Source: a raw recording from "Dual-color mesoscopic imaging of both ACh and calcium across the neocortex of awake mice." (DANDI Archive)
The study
The authors image acetylcholine (ACh) and calcium together across the dorsal neocortex of awake, head-fixed mice free to run on a wheel, and relate both signals to behavioural state.

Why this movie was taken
It is one of many sessions (spontaneous, drifting gratings or air puffs); this one has no stimulus. Adult C57BL/6J mouse grabAM06 received neonatal AAVs for both sensors (synapsin promoter) and was imaged through the intact skull. Left panel: ACh3.0, extracellular ACh. Right panel: simultaneous jRCaMP1b, neuronal calcium. Both show dF/F corrected for haemodynamics with a 395 nm control channel; brighter is higher. Both hemispheres, anterior up (possibly mirrored); midline and surroundings masked black. Grey ranges: ACh -1.1 to +1.4%, calcium -2.3 to +3.6%, so brightness is not comparable between panels. 200 frames, 0 to 59.7 s, about 0.3 s apart, each averaging three 10 Hz frames; median filtered and smoothed, so single cells and fast events are not resolved. Scale not recorded. Locomotion: before the start to 4.3 s, 14.9 to 28.1 s, and 55.5 s to past the end. Wheel speed and pupil area were also recorded.

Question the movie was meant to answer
How do ACh and calcium signals vary over space and time across the cortex, and how, if at all, do they relate to each other and to the animal's behaviour?

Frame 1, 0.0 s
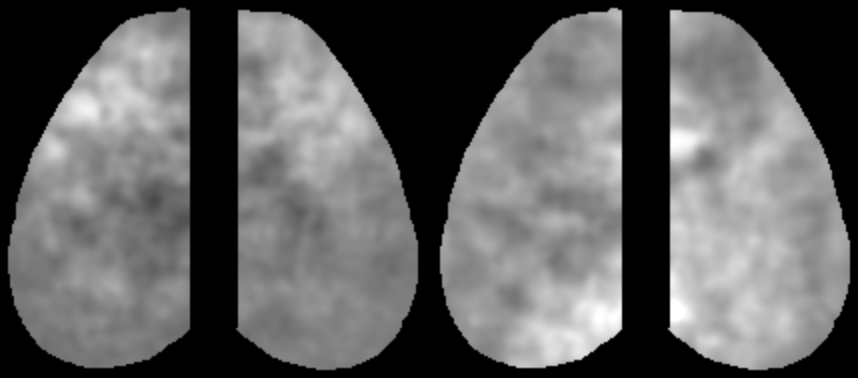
Two coupled systems are being filmed: cortical neurons, whose spiking and synaptic input raise the calcium reported by jRCaMP1b, and the cholinergic axons that bathe them in ACh, reported by ACh3.0 on neuronal membranes. Most of this ACh comes from basal forebrain neurons. In other work their firing rises with arousal and running, and their projections are topographic, so release need not be uniform across cortex. ACh acts through muscarinic and nicotinic receptors on pyramidal cells and interneurons, shifting excitability and desynchronising local activity. With no stimulus here, spontaneous transitions between running and rest test whether the two signals follow behaviour together or separately.

The mouse is already running, so this is mid-bout, not an onset. ACh is raised mainly in frontal and anterolateral cortex of both hemispheres, probably motor areas, while posterior cortex sits near baseline and medial parietal cortex dips lower. Calcium follows a different map: it is highest in posteromedial cortex, probably retrosplenial and medial visual areas, with another focus beside the midline farther forward. The midline foci could include residual signal from large vessels. Cholinergic tone and neuronal activity are therefore spatially mismatched at this moment, though one frame cannot link either to running.

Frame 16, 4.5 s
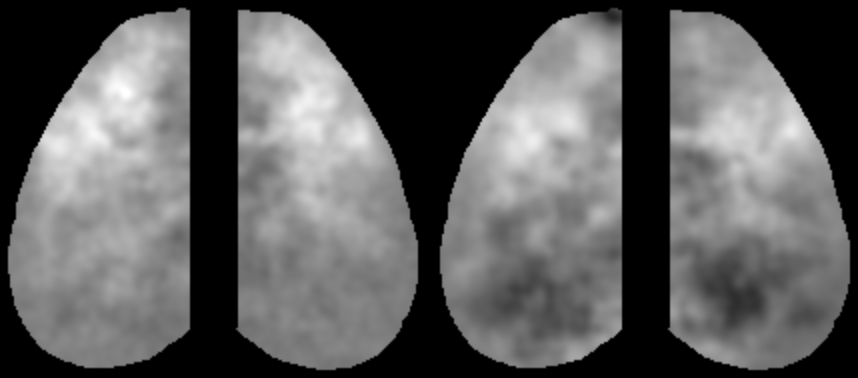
Both systems fluctuate within the running bout, then reorganise together around its end at 4.3 s. Frontal ACh is not held up throughout the run: it fades by about 1.5 s and then hovers around baseline. The posteromedial calcium rise also subsides by 1.5 s but returns at 3.3 s, so posterior neurons stay above baseline through the run while frontal calcium repeatedly dips. ACh starts up again before the mouse has stopped: it rises across cortex at 3.9 s and concentrates by 4.2 to 4.5 s in frontal and anterolateral cortex of both hemispheres, returning to near baseline posteriorly. Neurons in frontal and probably somatomotor cortex become more active from 4.2 s too, whereas calcium falls sharply in posterior, probably visual, cortex on both sides.

The two maps therefore now overlap anteriorly, unlike at the start, but diverge posteriorly. The visual dip may reflect loss of running-related drive, which raises visual activity in other work; the anterior rise could accompany braking, postural or facial movement. Because the ACh rise leads the stop, it fits slowing or the decision to stop better than stillness itself. Basal forebrain input could support the anterior activation, but shared behavioural drive is equally plausible, and one stop cannot separate these from spontaneous fluctuation.

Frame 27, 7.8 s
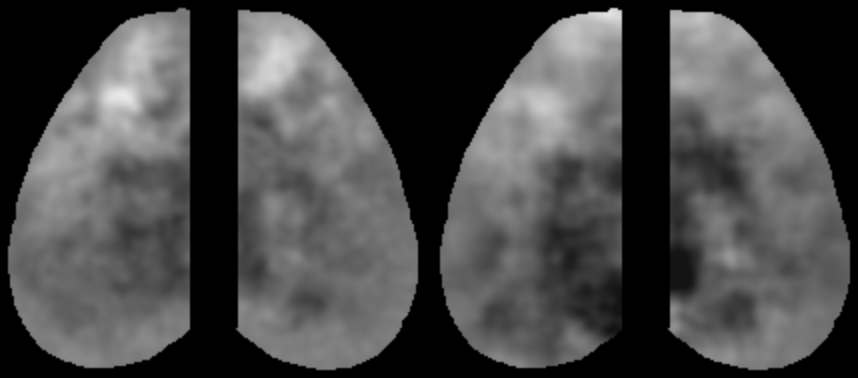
With the mouse now at rest, both systems settle into a front-to-back split. Anterior cortex keeps high cholinergic tone and active neurons, while medial and posterior neurons are suppressed. By 5.1 s the calcium dip has spread from visual areas into medial parietal and probably retrosplenial and hindlimb somatosensory or motor cortex, too widespread to reflect loss of visual drive alone. It partly recovers by 7.2 s, then deepens again near the midline, so it fluctuates rather than simply decaying.

ACh contracts from anterolateral into frontal cortex, brightens there on both sides around 5.7 s, then wanes but remains raised. Frontal release therefore outlasts running by over 3 s, and braking alone is unlikely to explain it; lingering arousal or facial movement is plausible. Its restriction suggests that a subset of basal forebrain neurons is driving it. ACh also dips weakly in medial cortex, partly matching calcium, though residual haemodynamics could contribute to shared midline dips.

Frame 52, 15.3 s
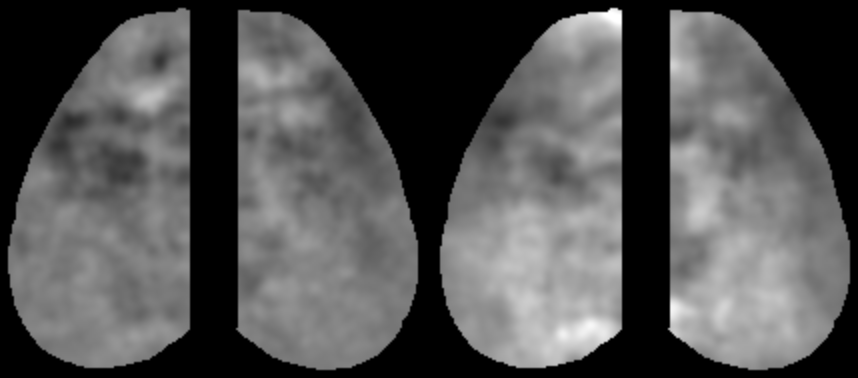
Run onset at 14.9 s coincides with recruitment of posterior cortex. During rest, neurons in medial parietal, retrosplenial and probably medial visual cortex dropped in repeated bilateral waves, deepest around 10.2 s and again posteriorly at 12.9 s, with partial recoveries between, while frontal neurons stayed comparatively active. The dips suggest slow, synchronous network states typical of quiet wakefulness in other work. They were still present at 14.1 to 14.7 s, but by 15.3 s, 0.4 s into running, posterior calcium has risen by 2 to 3% dF/F on both sides. Anterolateral activity had already fallen by 14.1 s, and frontal calcium changes little at onset. This resembles the opening run, strengthening the idea that locomotor or arousal drive supports posterior activity.

ACh moves with calcium in the same posterior cortex: its medial dip, deep during the rest waves and again at 14.7 s, fills in over these 0.6 s, a rise of about 0.4% that brings it to baseline rather than far above it. Frontal ACh does not share this; patchily raised through rest, it has weakened to baseline, and anterolateral ACh stays low. Cholinergic input therefore changes locally at onset, up posteriorly and not anteriorly, though movement or residual blood flow could contribute to the banded anterior pattern and to shared changes.

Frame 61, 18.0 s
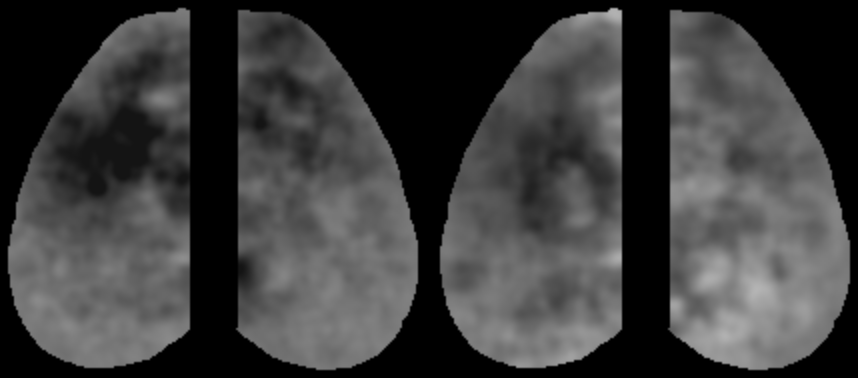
The running onset strongly recruits posterior neurons on both sides only briefly, and the hemispheres then diverge. Posterior calcium stays high on both sides at 15.6 s, but by 16.2 s it has dropped in one hemisphere while the other remains active. That side also becomes patchy, yet keeps a posterior focus, probably visual or parietal, through 18.0 s. Continued running therefore does not hold posterior cortex uniformly active; onset-related drive probably fades or gives way to local fluctuations.

Posterior ACh completes its own onset rise at 15.6 s, reaching 0.2 to 0.3% above baseline on both sides, about 0.6% above its level just before the run, and is gone by 16.5 s. It thus rises and falls with posterior calcium but is briefer than the activity of the more active hemisphere. Frontal ACh goes the other way, falling below baseline on both sides by 15.9 s, and the loss spreads across probably somatomotor cortex by 16.5 to 16.8 s. It partly recovers at 17.4 s before dropping to the display floor in one hemisphere at 18.0 s. Calcium dips in the same hemisphere, partly overlapping but reaching farther back. Reduced local cholinergic release could contribute, but incompletely corrected running-related blood flow, which should affect the green ACh sensor more, is a serious alternative.

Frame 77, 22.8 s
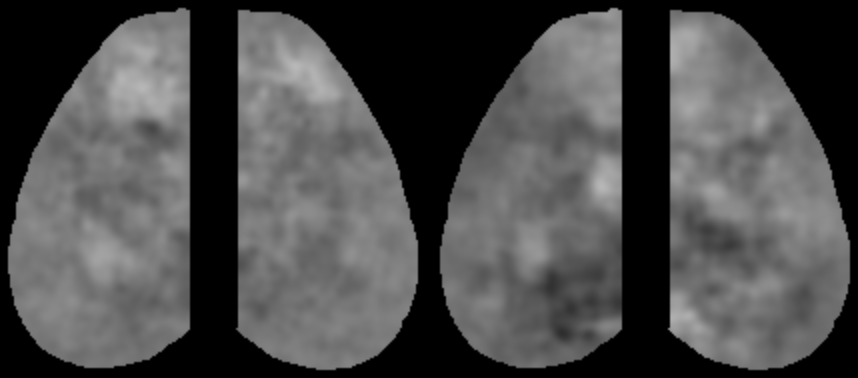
With the mouse still running, both systems pass through opposite states. Frontal and probably somatomotor ACh stays low, deepest around 18.9 s in the hemisphere that fell first, and recovers to near baseline by 20.7 s. Meanwhile posterior neurons become active again, this time on both sides, peaking around 20.1 to 20.4 s, then dropping by 21.3 s and only partly returning, mainly in one hemisphere, at 21.9 s. Posterior recruitment therefore recurs within a run, with anterior ACh below baseline.

A narrower anterior ACh dip at 21.3 to 21.9 s has a partial counterpart in calcium, so residual vascular or movement signal is plausible. By 22.8 s ACh is raised frontally on both sides, frontal neurons are more active and medial posterior neurons are suppressed, clearly so in one hemisphere. This resembles the earlier rest map, but the dip is shallow and brief compared with rest, and the mouse is also running more slowly: mean wheel speed is 6.7 cm/s over 21 to 24 s, against 10.4 cm/s in the preceding 3 s. Reduced locomotor drive could therefore explain it, so it does not argue against a link between running and posterior activity, although fluctuating arousal, facial movement or internal network dynamics probably modulate that activity within the run.

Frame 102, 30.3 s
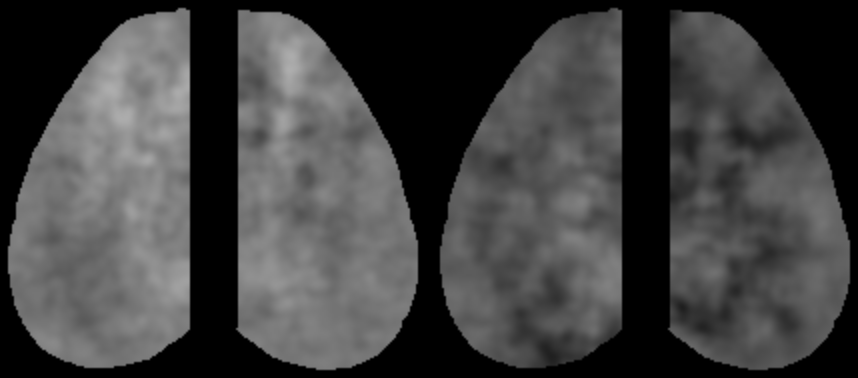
Posterior neurons fire up again while the mouse runs, then activity declines across much of the cortex around the stop at 28.1 s. Calcium is high in posterior cortex of both hemispheres at 24.0 s, is strong posteromedially at 25.2 s and peaks at 25.8 s, at nearly 2% dF/F, across probably retrosplenial, medial visual and medial parietal cortex; it is largely gone by 26.4 s, before running ends. Posterior ACh rises mildly at 24.0 s but is near baseline at the 25.8 s peak, so it does not track it.

Frontal ACh is low at 25.2 s but back at baseline by 25.5 to 25.8 s, so posterior activity does not need low anterior ACh. Around the stop, frontal and somatomotor ACh jumps on both sides, already raised at 27.9 s and highest at 28.2 s, as it did around the first stop. This time it lasts under a second: it dips at 29.1 s and rises again at 30.0 s.

Neurons do not share the rise. After stopping, calcium sinks below baseline in patches, including frontal cortex, with one posteromedial focus briefly spared. A frontal ACh rise thus accompanies both stops, while anterior neuronal activation followed only the first. The pupil is at its largest of the clip over 27 to 30 s, so waning arousal is an unlikely cause of the calcium decline; loss of locomotor drive fits better.

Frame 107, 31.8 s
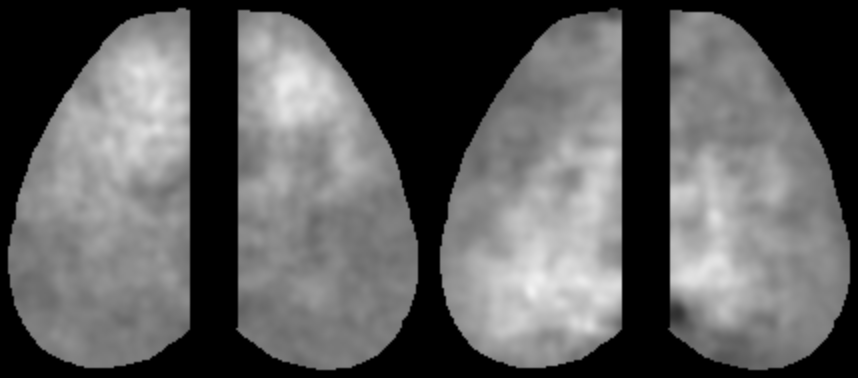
Posterior neurons switch on together while the mouse is at rest, 3.7 s after it stopped. Medial and posterior calcium is low on both sides at 30.6 s and partly recovers by 30.9 s. Between 31.5 and 31.8 s it jumps across probable visual, retrosplenial and medial parietal cortex, more broadly in one hemisphere, while frontal cortex changes less. Such abrupt bilateral recruitment after a quiet phase suggests a synchronous network transition, though an arousal fluctuation or facial movement could also trigger it. Running is not required.

Frontal ACh falls at 30.9 s, recovers by 31.2 s and climbs to a strong bilateral rise at 31.8 s, while posterior ACh stays near baseline. The ACh rise thus begins before the calcium jump but in different cortex, so a shared arousal signal is more plausible than local cholinergic drive. Posterior recruitment has now occurred with frontal ACh low, at baseline and high, so frontal cholinergic tone does not set it.

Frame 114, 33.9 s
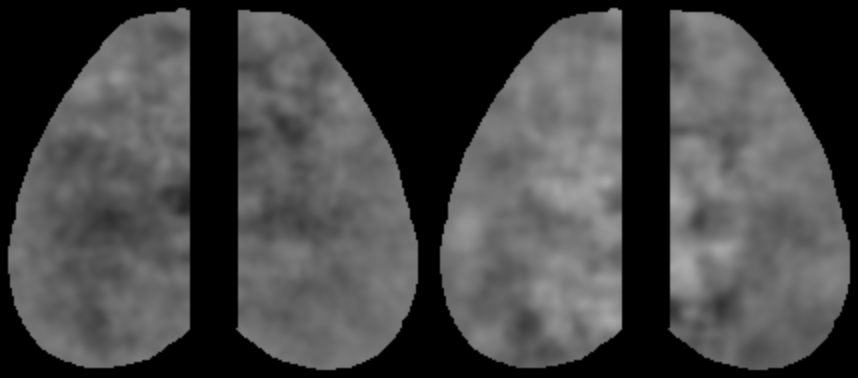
Posterior neurons fire only briefly, whereas frontal ACh outlasts them and then drains away, all while the mouse stays at rest. The posterior calcium rise weakens by 32.1 s and is largely gone by 32.4 s, when one hemisphere dips below baseline more widely. Meanwhile frontal ACh strengthens on both sides and holds through 32.1 to 32.7 s. Sustained frontal release therefore does not keep posterior neurons active; a shared arousal change may start both, with different networks setting their durations.

Calcium partly recovers along medial frontal and posteromedial cortex at 33.0 to 33.6 s, then becomes patchier. A small frontal dip at 33.0 s appears at the same site in both signals, suggesting residual vascular signal there.

Frontal ACh declines in steps from 32.7 s, has halved by 33.6 s and is slightly below baseline by 33.9 s, with somatomotor and medial parietal cortex lower too. A decline over about 1.2 s is compatible with release ending, followed by clearance and sensor unbinding. The last step and the widespread undershoot are steeper, so a blood-flow or movement contribution to them is likely.

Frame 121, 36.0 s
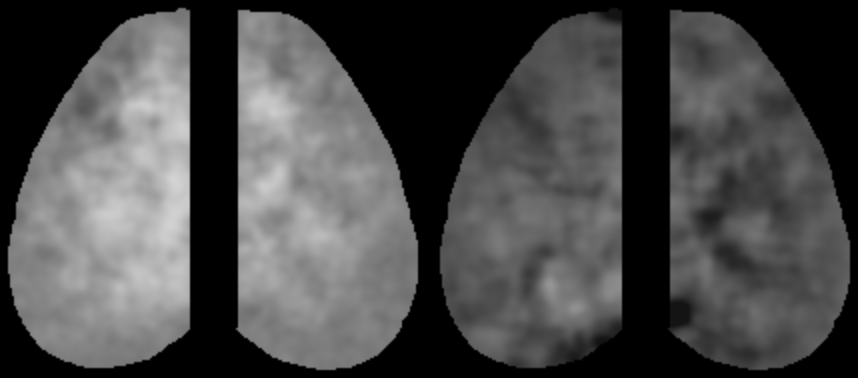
Cholinergic tone rises while neuronal activity stays low, so the two levels part company while the mouse rests. ACh recovers first in posterior cortex by 34.8 s, when a frontal dip remains. By 35.1 to 35.4 s it is mildly raised over much of both hemispheres, eases at 35.7 s, and at 36.0 s rises strongly from medial frontal into parietal cortex, more in one hemisphere. Neuronal calcium becomes patchy at 34.2 s, then falls to its lowest at 35.7 s, about 1% below baseline on average, sparing a posteromedial focus, probably retrosplenial or medial visual, in the hemisphere with more ACh. As ACh surges at 36.0 s calcium partly recovers on both sides, so the last step moves in the same direction in both systems although neurons remain suppressed.

Unlike the earlier frontal rises, this one suggests that a broader set of basal forebrain neurons can be recruited without running. ACh could dampen summed activity by desynchronising neurons or recruiting inhibition, but calcium had already fallen before the strongest ACh rise and then turned upward with it. Two overlapping processes are more plausible: a slow quiet network state, and a brief pulse that lifts both signals a little. Falling blood volume, if incompletely corrected, could also brighten the ACh sensor as activity declines.

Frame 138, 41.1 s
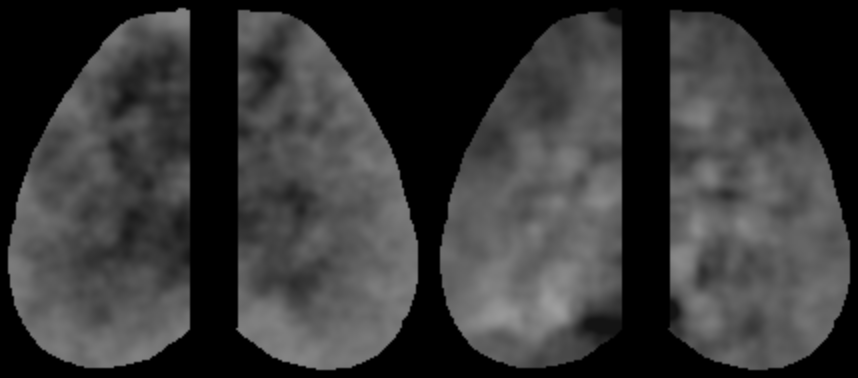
Cortical ACh swings repeatedly while the mouse rests, and neuronal activity joins some swings but not others. The broad ACh rise is gone by 36.3 s, and by 36.9 s neurons are suppressed mainly in one hemisphere, especially posteriorly. Calcium partly recovers by 37.8 s with ACh slightly below baseline. At 38.1 s ACh jumps on both sides within one 0.3 s step, highest in somatomotor cortex and strong from frontal into parietal cortex. Medial parietal and posteromedial neurons become active in the same step, making this a joint pulse. It holds in ACh at 38.4 s, when calcium is already fading.

Both fall together by 39.0 s, ACh below baseline and posterior calcium with it, while lateral neurons in one hemisphere become more active. After a weak rebound at 40.2 s, ACh drops across frontal and medial parietal cortex by 41.1 s, while posterior neurons begin to recover, mainly in one hemisphere.

Bursts of basal forebrain firing linked to small arousal changes or facial movements could drive the ACh rises without locomotion; in other work facial movement strongly predicts cholinergic axon activity (PMC10238096). The rapid, widespread drops below baseline, however, make some residual blood-flow or movement signal likely.

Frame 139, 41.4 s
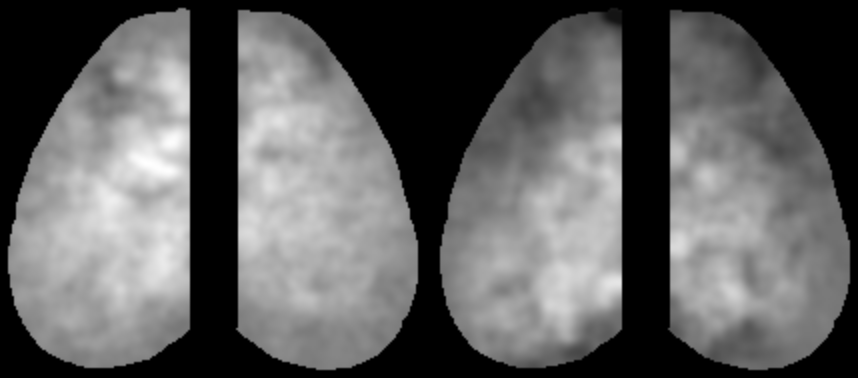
Cholinergic tone and neuronal activity rise together here, in overlapping cortex, with the mouse still at rest. Within 0.3 s ACh goes from below baseline to clearly raised from medial frontal through parietal cortex on both sides, more in one hemisphere. Neurons in medial parietal, retrosplenial and medial visual cortex become more active bilaterally, while anterolateral neurons stay at or below baseline. Like the 38.1 s pulse, and unlike the 31.8 s event, where ACh rose frontally and calcium posteriorly, the two maps share medial cortex, although ACh extends farther forward and to the side.

A synchronous basal forebrain burst, perhaps with a small arousal change or facial movement, could drive both. Yet a broad ACh rise at 36.0 s left neurons below baseline, so ACh alone does not set the level of activity. Posterior calcium was already recovering at 41.1 s. Release can raise the sensor this quickly, but the brightest ACh is a narrow, vessel-like streak in one hemisphere, so residual blood-flow or movement signal probably exaggerates the swing.

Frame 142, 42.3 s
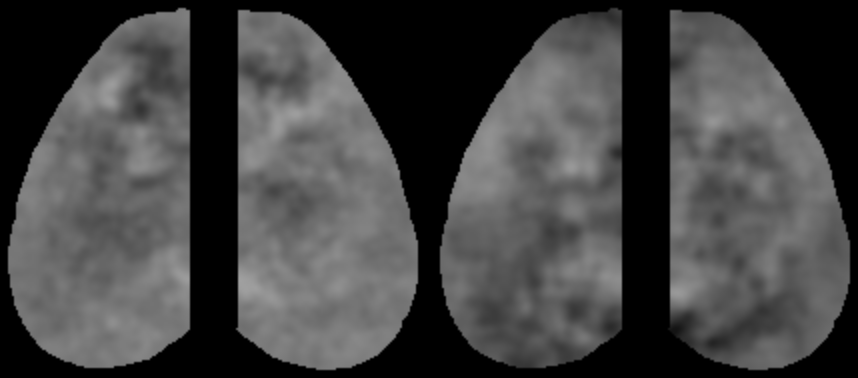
The joint rise proves to be a brief pulse, which both systems leave within about 0.9 s while the mouse stays at rest. Neuronal activity fades sooner: by 41.7 s posterior calcium has shrunk to medial patches, while ACh stays raised in frontal and medial cortex, longest anteriorly. As after 31.8 s, cholinergic tone slightly outlasts posterior activity, so continued ACh is not enough to sustain it.

By 42.3 s visual and medial parietal neurons are below baseline on both sides, sparing small posteromedial foci, while anterolateral neurons are slightly more active. This reverses the 41.4 s calcium map and probably marks another swing of slow, synchronous network activity at rest.

ACh falls in steps through 42.0 s, compatible with release ending, followed by clearance and sensor unbinding. That would return it to tonic level, as in posterior cortex, but the patchy frontal undershoot needs reduced tonic release or residual signal. A dark spot beside a bright one at 42.0 s favours vessel or movement contamination there.

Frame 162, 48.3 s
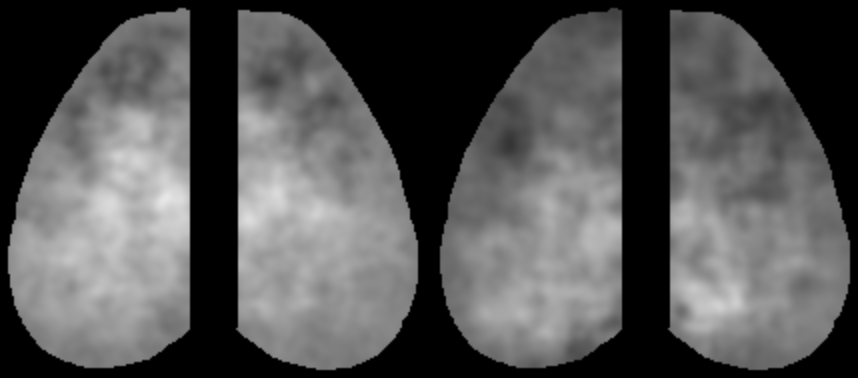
Cholinergic tone and neuronal activity rise together again while the mouse rests, after several seconds in which ACh swings without them. ACh dips across frontal and medial parietal cortex at 43.2 s, largely recovers posteriorly by 44.4 s, then drops frontally on both sides at 45.3 s. At 46.5 s it rises briefly and broadly, including frontal cortex on both sides, more in one hemisphere, and by 47.4 s it is low again. Neurons do not follow that pulse: calcium stays mostly near or below baseline, with brief medial activity in one hemisphere at 45.3 s and deep posterior suppression in the other at 47.4 s.

By 48.3 s that suppressed posterior cortex is active, along with its counterpart, while anterolateral neurons change little. ACh is now high from medial somatomotor into parietal cortex, overlapping calcium medially, as at 41.4 s, but frontal cortex remains slightly low. Two ACh pulses 1.8 s apart thus differ both in frontal reach and in whether neurons join, so different basal forebrain subsets may contribute. Shared arousal or facial movement could drive both systems, since running is 7 s away. The repeated frontal dips at similar sites mostly lack matching calcium dips, so reduced tonic release or residual blood-flow signal remains possible.

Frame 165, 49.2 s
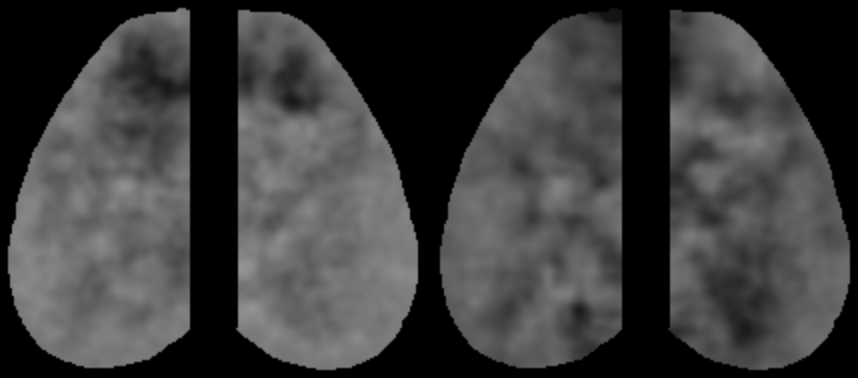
The joint rise ends as another brief pulse, with neurons leaving it first while the mouse rests. Calcium drops across posterior cortex within 0.3 s, leaving a stronger medial somatomotor or parietal patch in one hemisphere at 48.6 s. By 49.2 s activity is patchy, and visual cortex in the other hemisphere, among the most active at 48.3 s, is clearly below baseline. This fits a synchronous active phase giving way to a quiet one, although jRCaMP1b decays slowly, so the first step may include non-calcium signal.

ACh fades most by 48.6 s, stays slightly raised in medial parietal cortex, and settles slightly below baseline by 49.2 s, as expected if release stops and ACh is cleared. Frontal ACh, however, sinks deeper on both sides, so it is not following the same release. Its dips now partly overlap low calcium near the frontal midline, so locally reduced cholinergic tone or residual blood-flow signal could explain this.

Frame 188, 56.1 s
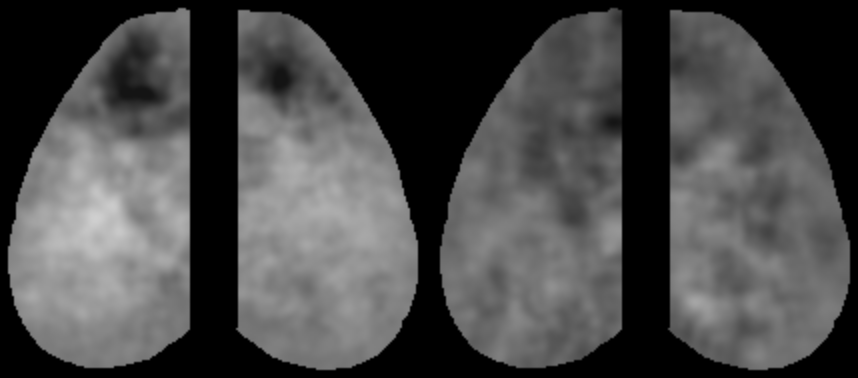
Cholinergic tone splits from front to back: the rest of cortex receives repeated ACh pulses, roughly 2 s apart, while frontal ACh stays low, through rest and into a new run. After a cortex-wide trough at 49.8 s, ACh is raised from somatomotor to posterior cortex on both sides at 50.4 s, weaker at 51.6 s, raised again at 52.8 s, below baseline at 53.7 s and raised at 54.0 to 54.3 s. It is high again at 56.1 s, 0.6 s into running, most strongly in one hemisphere's parietal or somatosensory cortex. Similar rises at rest mean this one cannot be credited to running alone.

Neurons skip most of these pulses, showing mainly patchy posteromedial activity, but join the one at 54.0 s, when somatomotor, medial parietal and visual calcium rises on both sides for a single frame. Calcium is then low across much of cortex at 54.9 s and recovers to near baseline by 56.1 s, without the strong posterior recruitment seen 0.4 s into the 14.9 s onset; prior network or arousal state may set that response, and this run starts slowly.

The frontal preference of ACh during the first rest is therefore not fixed. Low frontal ACh here coincides with the smallest pupil of the clip, about 60% of the session median, which fits low arousal, though a slow residual blood-volume change at similar sites is also possible.

